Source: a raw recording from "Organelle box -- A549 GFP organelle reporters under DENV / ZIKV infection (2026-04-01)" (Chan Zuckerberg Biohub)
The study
Live A549 human lung adenocarcinoma cells, each well carrying one GFP-tagged organelle marker (SEC61B, TOMM20, EEA1 or CLTA), were imaged in 3D every 6 hours on a spinning-disk confocal, in two replicate wells each of uninfected, Dengue-virus-infected and Zika-virus-infected cells.

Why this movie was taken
It is one field of many in a systematic organelle collection, not chosen for what it shows. This field is from Zika-virus well C5; other fields with this marker cover Zika, Dengue and uninfected wells. Left panel: GFP-tagged EEA1, a marker for early endosomes, as the archive's maximum projection, which may not span the whole cell depth; gamma 0.7, fixed contrast, brightest parts can saturate. Right panel: label-free phase of the same field, one plane, reconstructed from brightfield. 0.352 µm per pixel. Only 4 frames, at 0, 6, 12 and 18 h after the first; filming began a few hours after virus was added, exact delay and dose not given. No channel reports which cells are infected. Cells can move, divide or detach unseen between frames. No correction for bleaching, drift or focus was added.

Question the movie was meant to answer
Do the distribution, number or brightness of EEA1-marked endosomes, or the shape and number of cells, change over 18 h in a Zika-virus-treated well, and would any change differ from uninfected wells?

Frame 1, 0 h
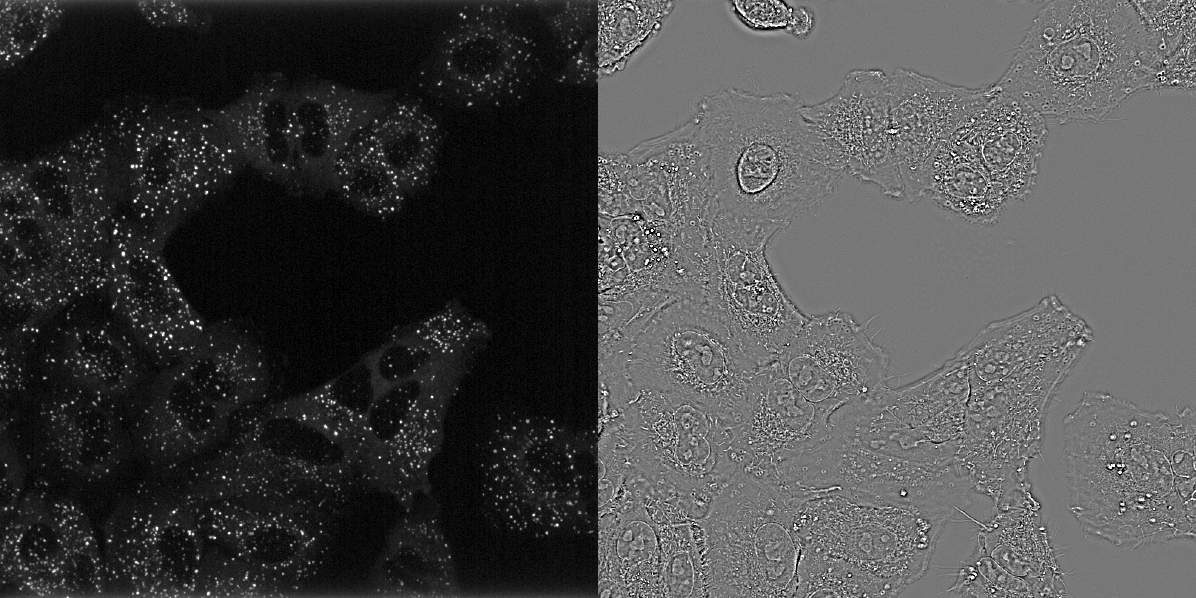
These A549 lung epithelial cells sort what they internalise through early endosomes, small vesicles marked here by GFP-tagged EEA1. EEA1 is a long tether that Rab5 and the lipid PI3P recruit from the cytosol, and it helps incoming vesicles dock and fuse before cargo is recycled or sent on to lysosomes. Zika virus is known to enter by clathrin-mediated endocytosis and fuse from acidic endosomes, then replicate on ER membranes. Since filming began hours after virus was added, the series mostly probes whether replication later disturbs endosomes or cell survival, rather than first entry.

At this point the endosomal system looks intact. Most cells hold many separate EEA1 puncta spread through the cytoplasm, over a faint haze that is probably unbound cytosolic EEA1 and is excluded from the nuclei. Puncta differ in brightness between neighbours, which could reflect expression, endosome size or cell height as easily as infection. The cells are mostly flat and spread, joined in a sheet bordering open substrate; one at the upper edge is compact and rounded, and one at the right contains prominent vesicles or droplets. Nothing here identifies infected cells, so this is a starting point, not an uninfected baseline.

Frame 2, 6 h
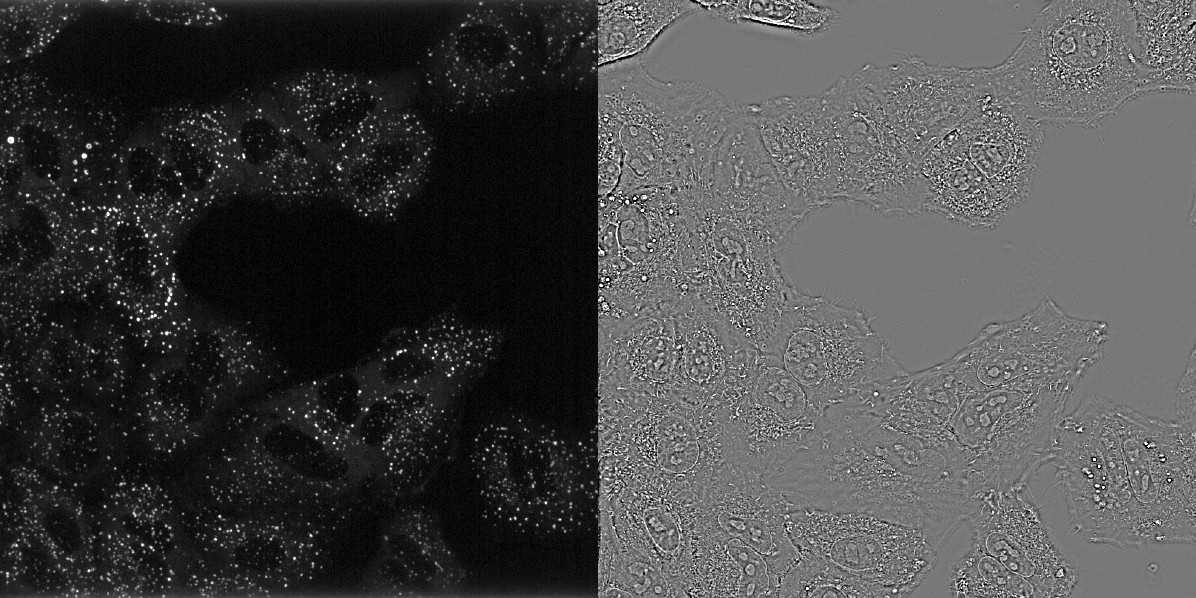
The early endosomes remain numerous and dispersed in nearly every cell, so the compartment has not collapsed or clustered across the sheet. The clear exception is near the left margin, where a few enlarged EEA1 structures, about 2 to 3 µm across, have appeared, at least one as a ring around a dimmer lumen. EEA1 is therefore coating the membrane of swollen vesicles, probably formed by endosome fusion, macropinocytosis or slowed maturation. Similar rings turn up in an uninfected well at the same time, so they need no virus to form.

The cells are also dividing. The cell with the sharply outlined nucleus at 0 h is no longer recognisable, and two adjacent nuclei lie near its place. Farther down the sheet, at the left and near the bottom, two more cells that had one nucleus have been replaced by close pairs of smaller nuclei. Each cell probably passed through mitosis in the interval, though no division was captured. The compact cell at the upper edge is elongated but still thick, and lies mostly outside the field, so its health cannot be judged. Neighbouring cells have shifted and extended along the open substrate, so some redistribution of puncta simply reflects cell movement.

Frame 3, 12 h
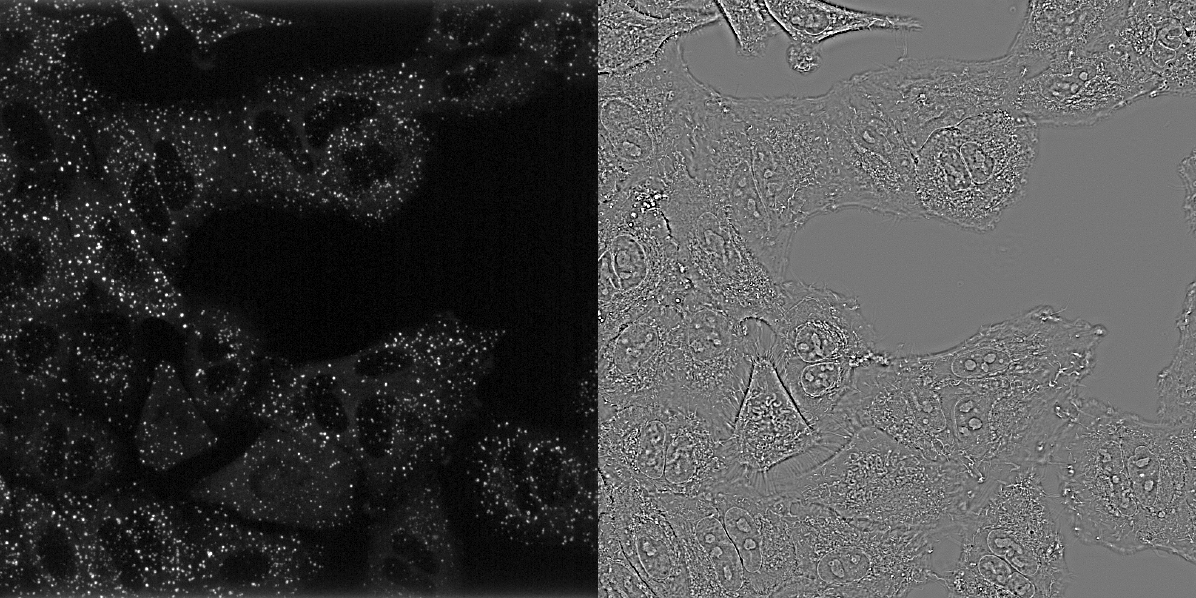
The early endosomal system stays dispersed, but individual cells now diverge. The enlarged EEA1 rings near the left margin are no longer identifiable, while ordinary puncta remain abundant there. Those swollen vesicles probably matured and lost EEA1, shrank or moved with their cell, so they do not mark progressive endosome swelling.

In the lower sheet, one cell has contracted into a compact triangle, leaving fine retraction fibres attached to the substrate. It and a broader neighbour have lost their nuclear outline, and diffuse EEA1 now fills the nuclear area. The broad cell's haze is roughly 70% brighter than in the flat cell there at 6 h. Both cells nevertheless keep about as many puncta per area as flat cells nearby, and the broad cell's are about as distinct as before. EEA1 has therefore not visibly left the endosomes; more likely the nuclear envelope opened, the cell thickened, or both. Mitotic entry explains this best, and contracted cells in uninfected wells show the same haze with retained puncta, but stress remains possible without a DNA marker.

Just above, two small, sharply outlined nuclei suggest recent division, and at the left a cell that had one nucleus now has two side by side. At the upper edge, thick elongated cells enter the field, one with a rounded body about 12 µm wide and poor in EEA1, perhaps a bleb or cell fragment. Most cells remain spread, so there is no sheet-wide cytopathic effect, and Zika's role is unresolved.

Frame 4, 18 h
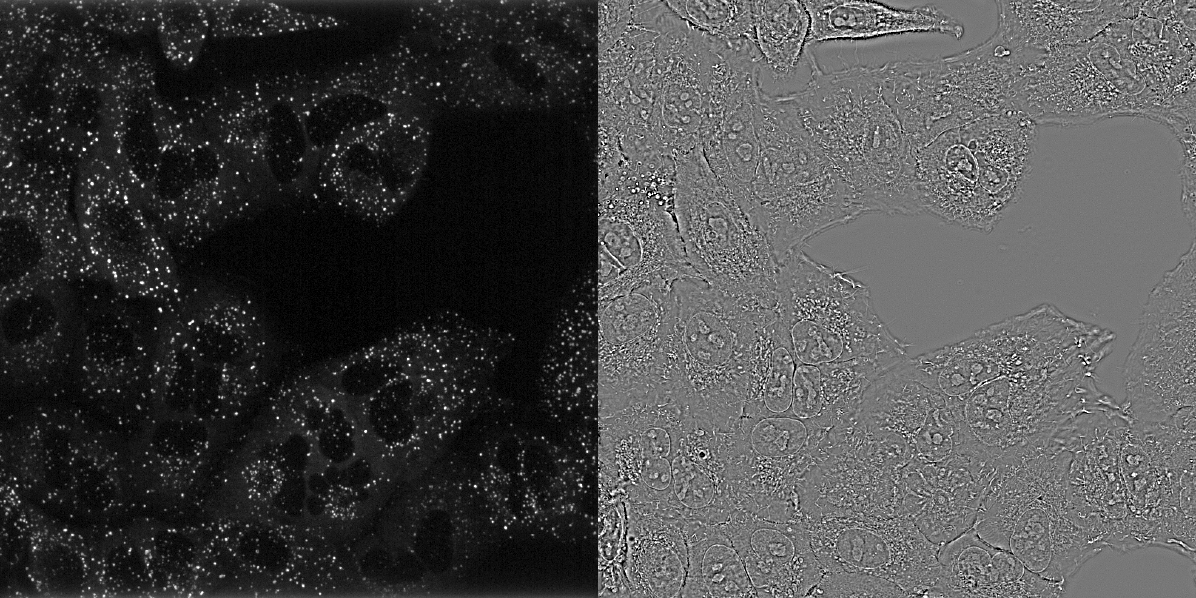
The sheet keeps growing and spreading, and its early endosomes stay dispersed in most cells. The contracted triangular cell and its retraction fibres are gone, replaced by flat cells with clear nuclei and no obvious debris. Four nuclei now lie in this neighbourhood, which held two at 6 h, and two small nuclei plus the contracted cell at 12 h. That count fits division of the triangular cell and re-spreading of its daughters better than death, although cells could have moved unseen.

Where its broad, hazy neighbour lay, nuclear exclusion is back and the EEA1 endosomes, which had stayed scattered, are brighter and gathered into two tight clusters. Several rounded or lobed areas without EEA1 lie between and around the clusters, some much smaller than a normal nucleus. If this is the same cell, its endosomes probably collected around two separated centrosomes as nuclei re-formed, as in two new sisters or one binucleate cell. The small areas are then plausibly nuclear lobes or micronuclei left by faulty chromosome segregation. Vacuoles are less likely, since phase shows no sharp refractile rims there, but without a DNA marker they are not excluded. Zika raises the frequency of multipolar spindles in HeLa cells [PMC5303270], yet A549 cells are tumour cells that could missegregate unaided.

The brightest endosomes remain in a cell at the left, so cell-to-cell differences persist. By 18 h the field shows no widespread endosome swelling, loss or cell death. Puncta per cell area and their typical brightness are close to those at 0 h and resemble fields from uninfected wells. A mild or slow Zika effect still cannot be told from low infection.

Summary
Early endosomes receive internalised cargo. Rab5 and PI3P hold EEA1 on their membranes, where it tethers incoming vesicles for fusion before cargo is recycled or degraded. At 0 h, most A549 cells held many scattered EEA1 puncta over a faint haze, probably cytosolic EEA1, that was excluded from nuclei. At 6 h this pattern persisted, except that a few swollen EEA1 structures, at least one ring-shaped, appeared near the left margin; they were not recognisable at 12 h. At several places a single nucleus was replaced by a close pair between frames. At 12 h a contracted cell with retraction fibres and its broad neighbour had diffuse EEA1 across the nuclear area but kept their puncta, which fits mitosis. By 18 h flat cells with clear nuclei occupied the contracted cell's place. Where the neighbour had been, endosomes formed two bright clusters beside several rounded areas that exclude EEA1. Meanwhile the sheet grew from roughly 70% to 85% of the field, narrowing the open substrate. Division and migration probably both contributed, although no division was captured directly.

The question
The movie and its companion fields answer this partly. EEA1 puncta stay dispersed, at about 80 per 1000 µm² of cell area throughout (78, 85, 83 and 83), and their typical brightness does not change. Three fields from two uninfected wells gave about 80 to 95, and two other Zika fields 80 to 89, so no endosome difference stands out. Swollen EEA1 rings and contracted, hazy cells also occur in uninfected wells. The sheet expands in every field, with no widespread rounding or detachment here. Total puncta per field rose less in the three Zika fields (29 to 48%) than in the three uninfected ones (51 to 65%), a possible hint of slower sheet growth. With two wells per condition, different starting cell cover and a less clear difference in cell cover itself, this does not establish a virus effect. No infection marker was used, so a small infected fraction or a slow effect could be missed; focus and bleaching are uncontrolled.

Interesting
1. EEA1 appears to stay on endosomes through probable mitosis. The 12 h hazy cells lose nuclear exclusion and the broad one brightens, yet puncta density remains near that of flat neighbours. Contracted cells in uninfected wells look alike. Confidence is moderate, because mitosis is inferred and projection mixes thickness with brightness. Test with a DNA dye, a PI3P probe and imaging every few minutes.

2. Two endosome clusters and several EEA1-excluding areas, some much smaller than a nucleus, replace the broad hazy cell at 18 h. They could be lobed nuclei or micronuclei after faulty division, or overlapping cells; vacuoles are less likely because phase shows no sharp rims. Zika causes multipolar spindles in HeLa and some other cell lines [PMC5303270], but a single cell cannot show that here. Confidence is moderate for abnormal nuclei, low for any viral cause. Test with DNA, lamin and centrosome labels, viral antigen staining and counts in uninfected wells.

3. A compact, granular unit at the upper sheet edge, apparently with two nuclei, keeps its outline for 18 h while neighbours spread. It could be a binucleate, arrested cell or two closely attached sisters; infection is only a guess. Confidence is moderate for the persistence, low for its cause. Test with membrane and DNA labels, a cell-cycle reporter and viral RNA staining.

